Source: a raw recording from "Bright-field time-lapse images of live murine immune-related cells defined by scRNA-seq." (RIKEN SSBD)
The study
The depositors filmed single live mouse cells, then isolated each with an automated cell picker and assigned its type by single-cell RNA sequencing. One set covers three cell lines (T cell, leukemia, hematopoietic progenitor), apparently imaged as a mixture (inferred from the file name); another covers primary blood CD4+ T, CD8+ T and B cells.

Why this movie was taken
It is one recording of many in a collection pairing live-cell images with sequencing-defined cell types, and was not chosen for a particular event. This cell was typed as the leukemia line. No treatment or stimulus is recorded; medium, temperature and substrate are unknown. Imaging is label-free bright field (Nikon Ti2-E, 20x, one focal plane); grey level is optical contrast and depends on focus. There are 30 frames, 1 min apart, 0 to 29 min, none dropped or averaged. The 32 x 32 µm crop was enlarged 4x to 400 x 400 px (0.08 µm per pixel), so fine detail is limited. It appears re-centred on the cell in each frame, so travel across the dish cannot be read. Any other cell in view is of unknown type.

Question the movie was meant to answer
What do the outline, surface and internal texture of this cell look like, and do they change over 29 min?

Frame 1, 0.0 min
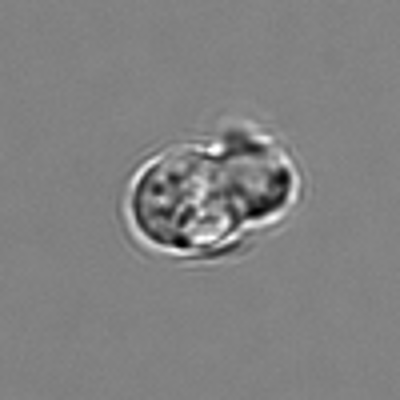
This is a single living mouse leukemia cell, a blood-lineage cell that normally grows in suspension. Beneath its plasma membrane, a thin actin-myosin cortex sets the outline: even tension keeps such cells round, while local contraction, weakening or actin polymerisation produces waists, blebs or ruffles. Inside, a large nucleus usually leaves limited room for mitochondria, vesicles and lipid droplets. With no stimulus recorded, the movie probes the cell's own baseline behaviour: whether its shape, surface and contents hold steady or remodel over half an hour, with sequencing supplying its identity.

At the start the cell is clearly not a resting sphere. It is about 13 µm long and has two unequal lobes joined at a shallow waist, with no boundary clearly separating them. Its sharp, continuous rim suggests an intact membrane. The larger lobe holds dark granules and a rounded, bright inclusion near the waist, possibly a vacuole; the smaller lobe is smoother inside with a dense margin. A blurred projection rises from the notch opposite, probably a bleb or ruffle outside the focal plane, though attached debris is possible. The two lobes could mean a polarised, migrating cell, a large cortical bulge, late division or two touching cells; one frame cannot decide, and no nucleus or chromosomes can be identified with confidence.

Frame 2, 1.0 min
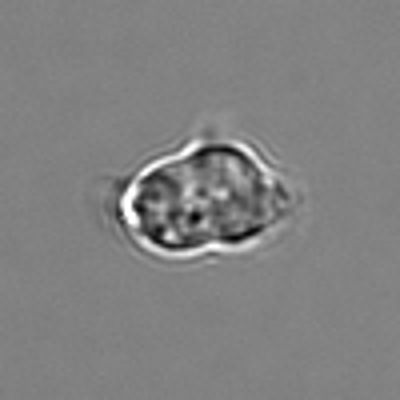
The cell is changing shape fast, probably because its actin-myosin cortex is being remodelled. Within one minute the formerly smaller lobe has broadened to match or exceed the other, and the waist now lies nearer the middle as a shallow indentation on both sides. Cytoplasm may have been squeezed through the waist by cortical contraction, as in other amoeboid blood cells, but rolling of a loosely attached cell could change its profile this fast, and the interior has altered too much to rule it out.

The expanded lobe now tapers into a thin, pale, granule-poor tip, probably a new actin-driven protrusion. At the opposite end the rim has become thick and bright with a faint dark blur beyond it, so membrane may also be lifting there outside the focal plane. The blurred projection from the notch has shrunk to a faint trace, which favours a retracting or reoriented bleb or ruffle over fixed debris. One compact dark granule now lies near the cell centre. The large bright inclusion is no longer recognisable, so my earlier vacuole reading is doubtful: it may have been a surface fold or simply left focus. The shifting, undeepened waist weakens the late-division idea, while two touching cells are not fully excluded.

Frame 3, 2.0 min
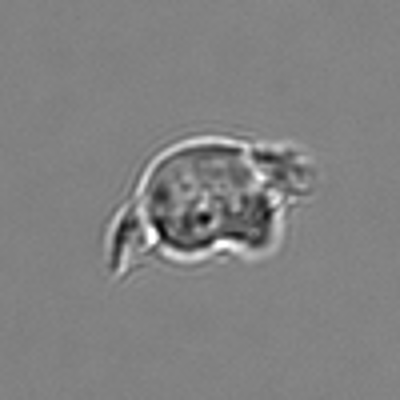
The cell has pushed sheet-like membrane out at both ends, spanning about 18 µm from tip to tip, while its body rounds up on one side. The tapered tip has become a ruffled, folded veil about 5 µm long, and a curved flap about 6 µm long now hangs from the opposite end, where only a faint blurred shadow was visible before. Such thin, angular, pleated shapes fit actin-driven lamellae or ruffles better than pressure-driven blebs, which are usually smooth and round. In HL-60 leukemia cells, free-standing actin sheets grow at about 12 µm per minute (PMC5614560), so both could have grown since the last frame, although part of the flap may already have existed out of focus.

Between the protrusions, the cortex has smoothed into a dome on one side, while the opposite notch persists and looks deeper. Losing half the waist argues further against late division or two touching cells, and suggests local, shifting cortical tension. A compact dark granule stays near the cell centre, probably the same one, so the interior is less mobile than the edge. With protrusions at both ends, no single front is established.

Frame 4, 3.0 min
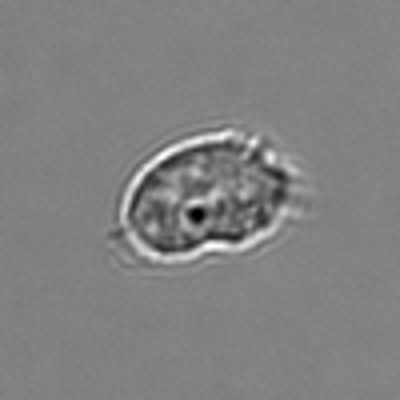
The cell has withdrawn or folded back most of the membrane it had extended, leaving a compact oval about 13 µm long. The 6 µm flap is gone from one end, where a smooth rim now carries only a tiny dark stub and a faint shadow. Ruffles can collapse within a minute when their actin disassembles or flows rearward; in HL-60 cells whole sheets last only about a minute (PMC5614560). The loss is therefore plausible, although the flap may partly have swung out of focus.

The opposite end stays active: its long veil has shortened into small, irregular folds with blurred streaks beyond them. This asymmetry hints at one dominant ruffling end, but one interval cannot show whether it is a front or a rear. The notch persists but is shallower, consistent with cortical tension evening out.

The dark granule remains near the notch, now with a stronger core and pale ring. Better focus probably explains this more than growth; it could be a lipid droplet or dense vesicle.

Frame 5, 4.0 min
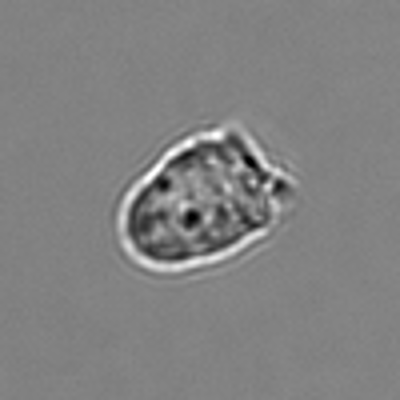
The cell is keeping a two-ended organisation: one end stays smooth and rounded, while the other folds its membrane for another minute. The ruffled end has exchanged its scattered folds for a straighter, angular edge about 4 to 5 µm long, ending in a small pointed projection. This fits actin reshaping a thin sheet better than a round, pressure-driven bleb. At the smooth end, the tiny stub is gone, so the flap there has not regrown. Persistent ruffling at one end strengthens the case for polarity, but front and rear remain unresolved without travel information.

The old notch has flattened almost completely, and only a slight concavity appears on the opposite flank. Cortical tension has probably redistributed, though rolling could contribute. Loss of the waist makes division or two touching cells unlikely.

The central granule persists with little displacement. A second dark spot now lies beneath the concave flank; it may have moved into focus, or be a fold rather than a new organelle.

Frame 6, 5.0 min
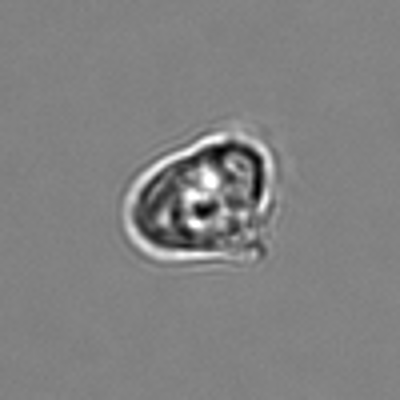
The cell is rounding part of its ruffled end into a smooth bulge, while membrane folding is now confined to one corner of that end. The straight, angular edge and its pointed projection have been replaced by a curved rim with a dense inner margin. Cytoplasm probably filled the thin sheet as its actin collapsed or flowed rearward; a broad pressure-driven bulge or a rolling cell would look similar. Beside it, the outline is still broken by small folds and a short stub along the flank, so actin-driven ruffling has probably shifted rather than stopped.

The opposite end stays smooth, so the two-ended organisation holds for another minute as the cell becomes more compact. The shallow concavity on the flank also persists.

Inside, the central dark granule is now irregular and flanked by bright patches. Vesicles may have regrouped around it, but a change in height or focus could explain this without new organelles. The second dark spot is no longer distinct, which favours a fold or focus effect.

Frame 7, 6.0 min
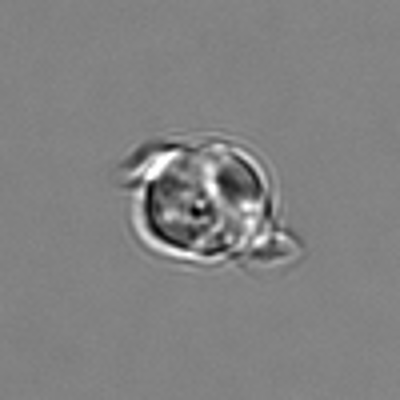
The cell has rounded its main body to about 10–11 µm across while extending thin membrane on two opposite sides, much as it did at 2 min. At the ruffling corner, the short stub has become a pointed, leaf-shaped protrusion about 5 µm long, joined by a narrow base. Its tapered form fits renewed actin-driven extension better than a round, pressure-driven bleb. Diametrically opposite, an oblique flap of similar length now leaves the shoulder between the smooth end and the old flank concavity. The pole of the smooth end keeps its even rim, so the two-ended organisation is loosened rather than reversed: a second ruffling site has opened beside the quiet pole. Rolling could have brought part of this flap into profile.

The flank concavity has gone, consistent with cortical tension evening out around the body. The central granule stays compact, but its large bright neighbours have dispersed, favouring a focus effect over lasting vesicle clustering. A new pale diagonal band may be a surface fold or the edge of an internal compartment; it is not evidence of division.

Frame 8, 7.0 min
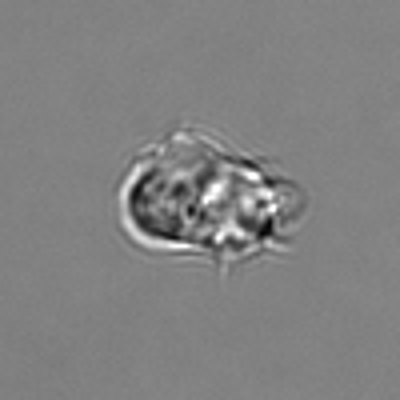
The cell has elongated again, drawing its round body into a broad, smooth end and a narrower, heavily folded end. The oblique flap has left the smooth side, which fits rapid actin disassembly or folding back, though part may have turned out of view. A low, thin-looking peak on the neighbouring flank could be the same membrane displaced or a new ruffle.

At the ruffled end, a faint, rounded sheet reaching about 3 µm beyond dense folds replaces the pointed leaf. It could be a thin lamella or a shallow bleb. A fine spike about 2 µm long now leaves the nearby flank, perhaps a filopodium, a retraction fibre or a fold seen edge-on. Ruffling has returned mostly to its earlier end, so polarity now looks like a recurring bias rather than a fixed state.

The dark granule stays near the centre with a pale ring, while the diagonal band has shortened to a bright patch. Its quick change favours a surface fold over a stable compartment boundary.

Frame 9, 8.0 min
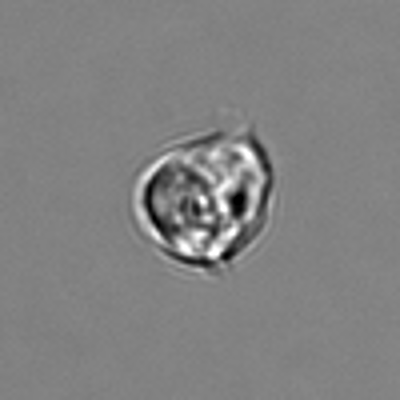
The cell has drawn its folded end back into the body, changing from an elongated form to a nearly round one about 11 µm across within a minute. Cortical contraction with collapse of the actin-rich sheet probably drove this, though tilting towards the viewer would also shorten its profile. This second rounding, after that at 6 min, suggests shape fluctuation rather than steady elongation.

The rounded sheet and fine spike are gone. A narrow, smooth-edged crescent now hugs the formerly ruffled side, perhaps a lamella folded against the body or a shallow bleb. A short peak with a faint blurred veil remains at one corner, so membrane activity is reduced rather than stopped.

The central granule probably persists beside a bright spot. A larger dark patch, about 2 µm long, has appeared on the formerly ruffled side; infolded membrane is likelier than a new organelle. A curved boundary around the granule's region could mark the nucleus, but a surface fold could produce it too.

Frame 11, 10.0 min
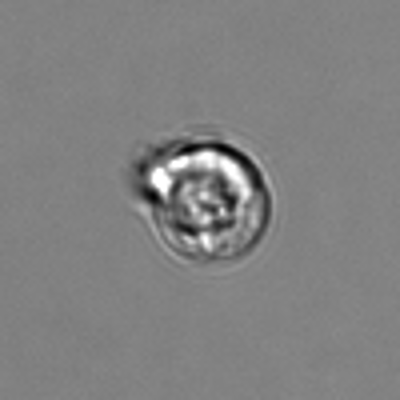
The cell has completed its rounding and then opened membrane activity on a new flank, about a quarter of the way round from the last site. Over the first minute the side crescent and the large dark patch disappeared, which favours a transient fold over an organelle, while a smooth, shallow cap swelled beside the old peak, perhaps a small bleb or a folded sheet. By 10 min the cap and peak are gone and the body is near-circular, about 9.5 µm across. Cortical tension has probably rounded it, but not evenly.

A ragged, blurred protrusion reaching about 2 µm now leaves a flank that was smooth a minute ago. A thick dark rim lined by a bright arc runs from it round the neighbouring side, probably steep membrane folded or tilted out of the focal plane. The protrusion may be a new ruffle or an older one carried round by rolling. The mottled centre still matches that of a minute before about as well as in most other minutes, so the interior gives no special support to a large turn. The recurring ruffling bias is nevertheless less secure.

A ring about 5.5 µm wide now encloses the mottled centre, probably the nucleus or a granule-rich region. The central dark granule can no longer be identified with confidence.

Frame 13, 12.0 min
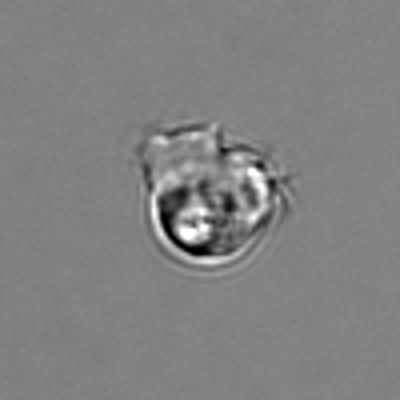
The cell is spreading a broad, thin sheet from the region where the blurred protrusion appeared at 10 min. By 11 min that flank has a straight edge with a pointed corner; a minute later the cell carries a nearly square, granule-poor veil about 6 µm wide, standing 3–4 µm beyond the rounded body. Its straight edge and sharp corners fit an actin-supported lamella or ruffle better than a pressure-driven bleb; folds or actin bundles may stiffen the corners. The active site also creeps round the body by about 20–30° each minute, always the same way. A ruffle spreading sideways along the cortex would do this, but so would slow turning of the whole cell, and the changing interior does not decide between them. Some of the sheet probably also came into focus.

Near the other shoulder, fine spikes or small folds 1–2 µm long appear by 12 min, so ruffling is not confined to one site. The rim opposite the veil stays smooth and rounded, consistent with cortical tension there.

The ring around the centre has vanished, so my nuclear reading is weakened. The new bright patch beside the dark rim may be refraction through a tilted body rather than a new vacuole.

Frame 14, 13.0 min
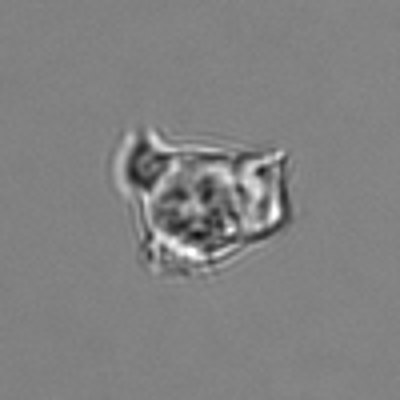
The cell has gone from one broad sheet to membrane outgrowths at three sites, losing its rounded profile and stretching to about 14 µm. The square veil is no longer on its flank; a dark, blurred knob about 4 µm across sits near its former corner, perhaps the sheet folding up out of focus or a bleb. The shoulder that bore fine spikes now carries an angular flap reaching about 4 µm, with a straight edge and pointed corner, which fits an actin-supported lamella. Because the flap resembles the lost veil, a turn of the whole cell could instead have carried the veil there.

The previously smooth opposite rim now has a ragged fringe, so its quiet cortex was not fixed, unless rolling brought older folds into profile.

A rounded, mottled region about 6–7 µm wide, possibly nucleus plus granules, is again outlined between the outgrowths. The large bright patch and thick dark rim have vanished, supporting refraction over a new vacuole.

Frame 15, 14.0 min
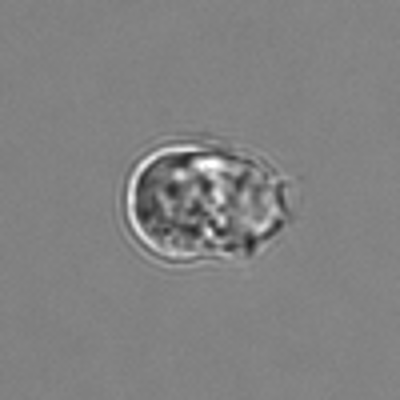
The cell has cut its three outgrowth sites back to one, returning to the two-ended form seen at 3–5 min: a smooth dome at one end and folded membrane at the other. The dark knob and the ragged fringe have both gone within a minute, leaving a continuous, evenly curved rim. Cortical actin-myosin tension has probably pulled this membrane back into the body. Loss of the knob this fast suits a retracting bleb or a collapsing ruffle, though it could have tilted out of view.

The angular flap has shrunk rather than vanished. Its end of the cell is still paler and poorer in granules, but now tapers to a small curved fold, with a short dark stub on the flank. This continuity favours folding in place over a turn of the whole cell.

The cell is now about 13 by 9 µm, with one shallow flank concavity. The central region has lost its clear outline, so it still cannot be called the nucleus. A bright patch has returned beneath one flank, probably through refraction.

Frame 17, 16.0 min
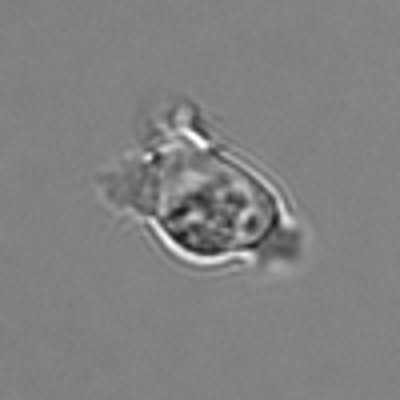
The cell has reopened membrane activity at its smooth end while keeping the folded end active, and the formerly smooth side becomes the busier one. By 15 min a pale, folded lobe about 4 µm high stands on one shoulder of the old dome, while the previously folded end carries a faint fringe. A minute later the lobe region has become a small knob, a straight-edged fold and a ragged veil reaching about 4–5 µm. Actin polymerisation probably drives these angular sheets; the knob could be a bleb or a fold seen edge-on.

At the opposite end, a blurred, blocky flap about 3 µm long replaces the fringe, stretching the cell to about 17 µm tip to tip. The smooth flank between them persists, favouring growth in place over complete rolling. The 14 min dome was therefore only a brief quiet state at one end.

Granules lie mainly away from the new veils, leaving a paler zone beside them, consistent with actin-rich cytoplasm excluding organelles. A ringed dark spot, probably the same one in both minutes, may be a vesicle or lipid droplet.

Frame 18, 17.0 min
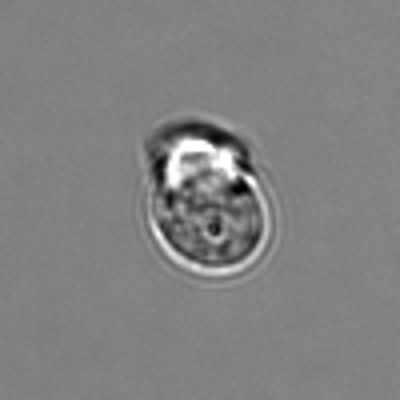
The cell has pulled in membrane at both ends and gathered what remains into one thick cap, shortening from about 17 to 12 µm tip to tip. The blocky flap has vanished, leaving a smooth dome on an even rim, as expected if cortical tension drew it in. At the other end, the knob, straight fold and ragged veil have been replaced by a smooth-edged cap nearly 9 µm wide.

The veils have probably curled together into a cup or collar, although a broad bleb filled with cytoplasm could look similar. The cap's intense contrast suggests steep, thick membrane partly outside the focal plane, so the bright arch is not evidence of a vacuole. The cell's long axis has also swung round, so tilting may explain part of the shortening.

A ringed dark spot, probably the same vesicle or lipid droplet, now lies deeper in the dome, about 3 µm from the rim instead of 2 µm, which fits the contents shifting as the cell rounds or turns.

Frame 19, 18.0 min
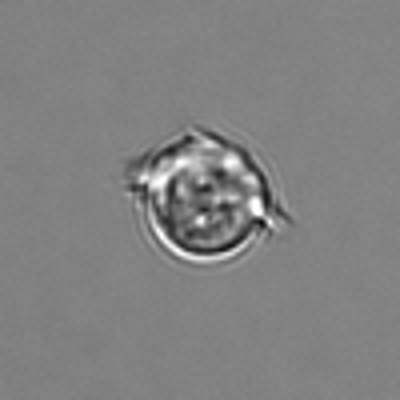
The cell has flattened its thick cap into a low, angular hood, bringing the body close to round again at about 10–11 µm. Actin in the folded cap probably disassembled or flowed rearward while the cortex drew membrane in, though the cap could also have tilted along the line of sight. A pointed peak and straight flanks now mark the hood, and fine spikes or folds about 2 µm long leave both sides where it meets the smooth dome. These may be the edges of one collar seen in profile, which favours the folded-sheet reading of the cap over a cytoplasm-filled bleb. The dome stays smooth, so membrane activity remains on the same side of the cell.

The bright arch has broken into small patches, as expected if it was refraction through steep membrane. Beneath the hood, a paler zone partly borders a mottled region about 6 µm wide, possibly nucleus plus granules. The ringed dark spot cannot be followed among several dark granules.

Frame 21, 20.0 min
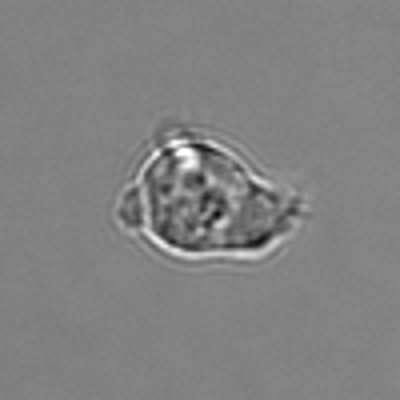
The cell first drew its body back to a sphere with membrane wedges on two opposite sides, then converted one wedge into a broad extension of the body. By 19 min the angular hood had given way to a smooth rim, while pointed, folded wedges about 4 µm long stood where the fine spikes had been, stretching the cell to about 17 µm. The wedges may be rapid actin-driven growth, but a tilted collar seen edge-on would also explain the hood's simultaneous loss.

By 20 min one wedge has shrunk to a smooth cap about 2 µm deep. The body's rim still runs across its base, which fits a small bleb over an intact cortex or a folded sheet. The other has merged into a tapering, granule-poor lobe with a frayed tip; cytoplasm has probably flowed in as cortical tension fell there. A blurred tuft on another flank shows ruffling elsewhere. The dark granule cluster stays near the centre, so the edge again remodels faster than the interior.

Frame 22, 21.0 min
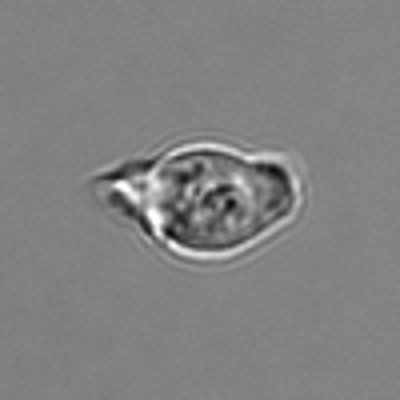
The cell has swapped the character of its two ends, growing a folded sheet from one while rounding off the other. The smooth 2 µm cap has become a pointed wedge about 5 µm long, with dark pleated edges and a bright central crease. The body's rim can still be traced across part of its base, so the wedge is probably a thin, actin-supported veil outside the main cortex. This weakens my small-bleb reading of the cap and favours a folded sheet that has reopened or turned into profile.

At the other end, the frayed tip has smoothed into a blunt, granule-poor lobe about 4 µm wide behind a slight shoulder. Its ruffle probably collapsed as cytoplasm filled the lobe. The tuft on the flank is gone, with the bright patch beneath it, which was probably refraction.

A dark granule near the centre, probably the same one, now has a dark arc beside it. The lack of large displacement argues against an end-for-end turn, though partial rolling remains possible.

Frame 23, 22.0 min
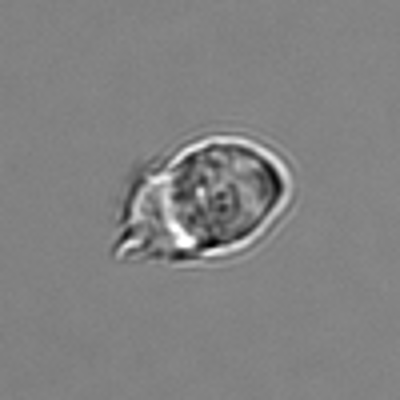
The cell is consolidating into a two-ended form: it has absorbed its blunt lobe into a smooth dome while broadening the opposite wedge into a wide veil. The lobe's shoulder has gone, leaving an even rim with a dense inner margin, as expected if cortical tension returned there and pushed cytoplasm back into the body. The cell has shortened from about 17 to 15 µm.

At the other end, the pointed wedge is now a granule-poor sheet roughly 6–7 µm wide, reaching 3–5 µm beyond the body and ending in a folded corner. Actin growth probably widened it, though a pleated sheet unfolding or turning into profile would look similar. The body's rim now runs across almost the whole base and granules stop at it, strengthening the view that this veil lies outside the main cortex.

Near the centre, two small dark spots within a faint arc replace the single granule. A focus change or slight turn is likelier than a granule splitting.

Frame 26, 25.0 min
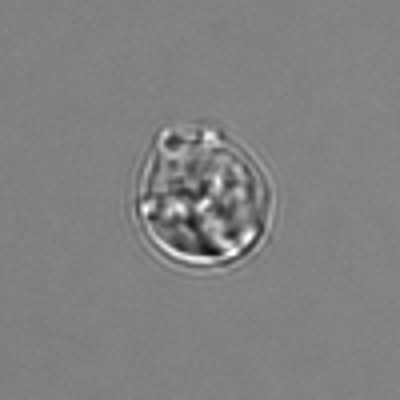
The cell has taken back its broad veil and rounded up again, leaving only short stretches of active edge. By 23 min the sheet had shrunk to crumpled folds with a frayed tip, while a fine spike rose from the dome. Sheets of HL-60 leukemia cells mostly end the same way, collapsing into a tangle of filopodium-like strands (PMC5614560). By 24 min the veil and spike were gone and the body was about 10 µm across, with ragged membrane on one shoulder. Actin disassembly and cortical tension probably drove this retrieval, though tilting may have hidden part of the sheet.

By 25 min that ragged shoulder has become a short, flattened edge between two small knobs about 3 µm apart, and a third bright knob sits on the neighbouring flank. One of the pair is a ring about 2 µm wide around a dark centre, perhaps a small bleb or a curled fold. A vesicle enclosed by folding membrane is possible, but no closure or uptake is visible, and a similar-sized ring deeper in the cell at 24 min cannot be linked to it.

The interior has turned coarsely mottled, and the paired dark spots are lost. Overlying folds or rolling explain this more readily than new organelles.

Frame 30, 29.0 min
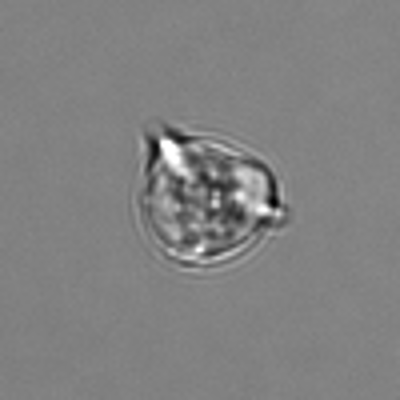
The cell holds a compact, nearly round form for about three minutes, then abruptly makes membrane projections at two sites. By 26 min the flattened edge and its knobs have gone, leaving a blurred tuft, then at 27 min a fine spike about 2–3 µm long, perhaps a filopodium or retraction fibre. By 28 min the body is close to a circle about 9.5–10 µm across, consistent with even cortical tension. Its edge is not wholly quiet: a small fold remains on one shoulder, and a low, lens-shaped bright spot, perhaps a flattened fold or small bleb, lies on the far rim. The ringed knob's rapid loss fits a bleb or curled fold, but uptake cannot be excluded.

By 29 min the shoulder rises to a creased peak, probably an actin-supported pleat like the 21 min wedge, although tilting could expose an existing fold. About a third of the way round, a pale, granule-poor bulge ends in a small beak, stretching the cell to 13 µm. The interior's shifting mottling still reveals no certain nucleus. Over 29 min, the cell repeatedly rounds and ruffles without settling on one front or showing division.

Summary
This leukemia cell probably keeps its body under cortical tension while its edge repeatedly pushes out and takes back thin membrane. Actin polymerisation probably builds the angular sheets and spikes, and actin disassembly with actin-myosin contraction probably retrieves them. No marker confirms either process here. In HL-60 leukemia cells, similar free-standing sheets are filled with actin, need Arp2/3, grow at about 12 µm per minute and last about a minute (PMC5614560). If this cell is alike, a sheet can form and vanish between two frames, so neighbouring frames need not show the same sheet.

The cell begins as a two-lobed form with a shallow waist (0 min). It extends sheets at both ends at 2 min, and the waist flattens by 4 min without deepening, which argues against division. Folding concentrates at one end from 3 to 5 min, then further sites open. The body rounds at 8–10 min, spreads a square veil by 12 min, and bears three outgrowths at 13 min but only one at 14 min. It stretches to about 17 µm at 16 min, compacts into a thick cap at 17 min and a hood at 18 min. Wedges and veils return at 19–22 min. The cell is compact again at 24–28 min, then projects at two sites at 29 min. Rolling or tilting may contribute to any single change.

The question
The movie answers the question partly. The outline clearly changes, between a near-circular body about 9.5–11 µm across (10, 18, 28 min) and extended forms of 13–18 µm (0, 2, 16, 19, 29 min; longest at 2 min). The surface combines smooth, continuous rim with folds, square or pointed sheets and fine spikes (5, 12, 18, 29 min), and active sites change within one to a few minutes.

Internal texture is answered least well. The cytoplasm looks granular and mottled. A dark granule, probably the same one, stays within 2 µm of the centre from 1 to 8 min, but bright patches and rings come and go with focus and tilt. No nucleus is identified with confidence. Whether the cell migrates cannot be read from a re-centred crop.

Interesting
1. The body's rim and granules stop at the base of some veils (20–22 min), and the 12 min veil is far smoother inside than the body. The veils may be thin actin sheets outside a persistent main cortex. HL-60 sheets likewise exclude a probe for cortical actin and disappear when Arp2/3 is inhibited (PMC5614560). Confidence is moderate. Live F-actin and membrane labels with fast z-stacks, with and without Arp2/3 inhibition, would test this.

2. The cell has two longer compact spells (8–11 and 24–28 min), separated by about twelve minutes of stronger protrusion with only brief partial rounding. This could reflect an excitable actin network alternating with contraction, but two spells in one cell prove no rhythm. Confidence is low. Longer 3D recordings of many cells, with and without myosin II inhibition, would show whether bursts exceed chance and need contraction.

3. Two other leukemia cells in this collection keep a thick tail at one end and ruffle mostly at the other for most of the half hour, whereas this cell shows no lasting tail. It may be a weakly polarised or loosely attached state of the same line. Confidence is low with so few cells. Scoring tail, attachment and sequencing profile across the whole set would test it.

4. The cup-like cap (17 min) and the ringed knob (25 min) resemble folds that could engulf fluid by macropinocytosis, although no closure or uptake is visible. In macrophages, ruffles can appear to close and still fall back if sealing fails (PMC8355319), so shape alone is weak evidence. Confidence is very low. Fluorescent dextran uptake, imaged in 3D with a membrane marker, would separate engulfment from folding or blebbing.

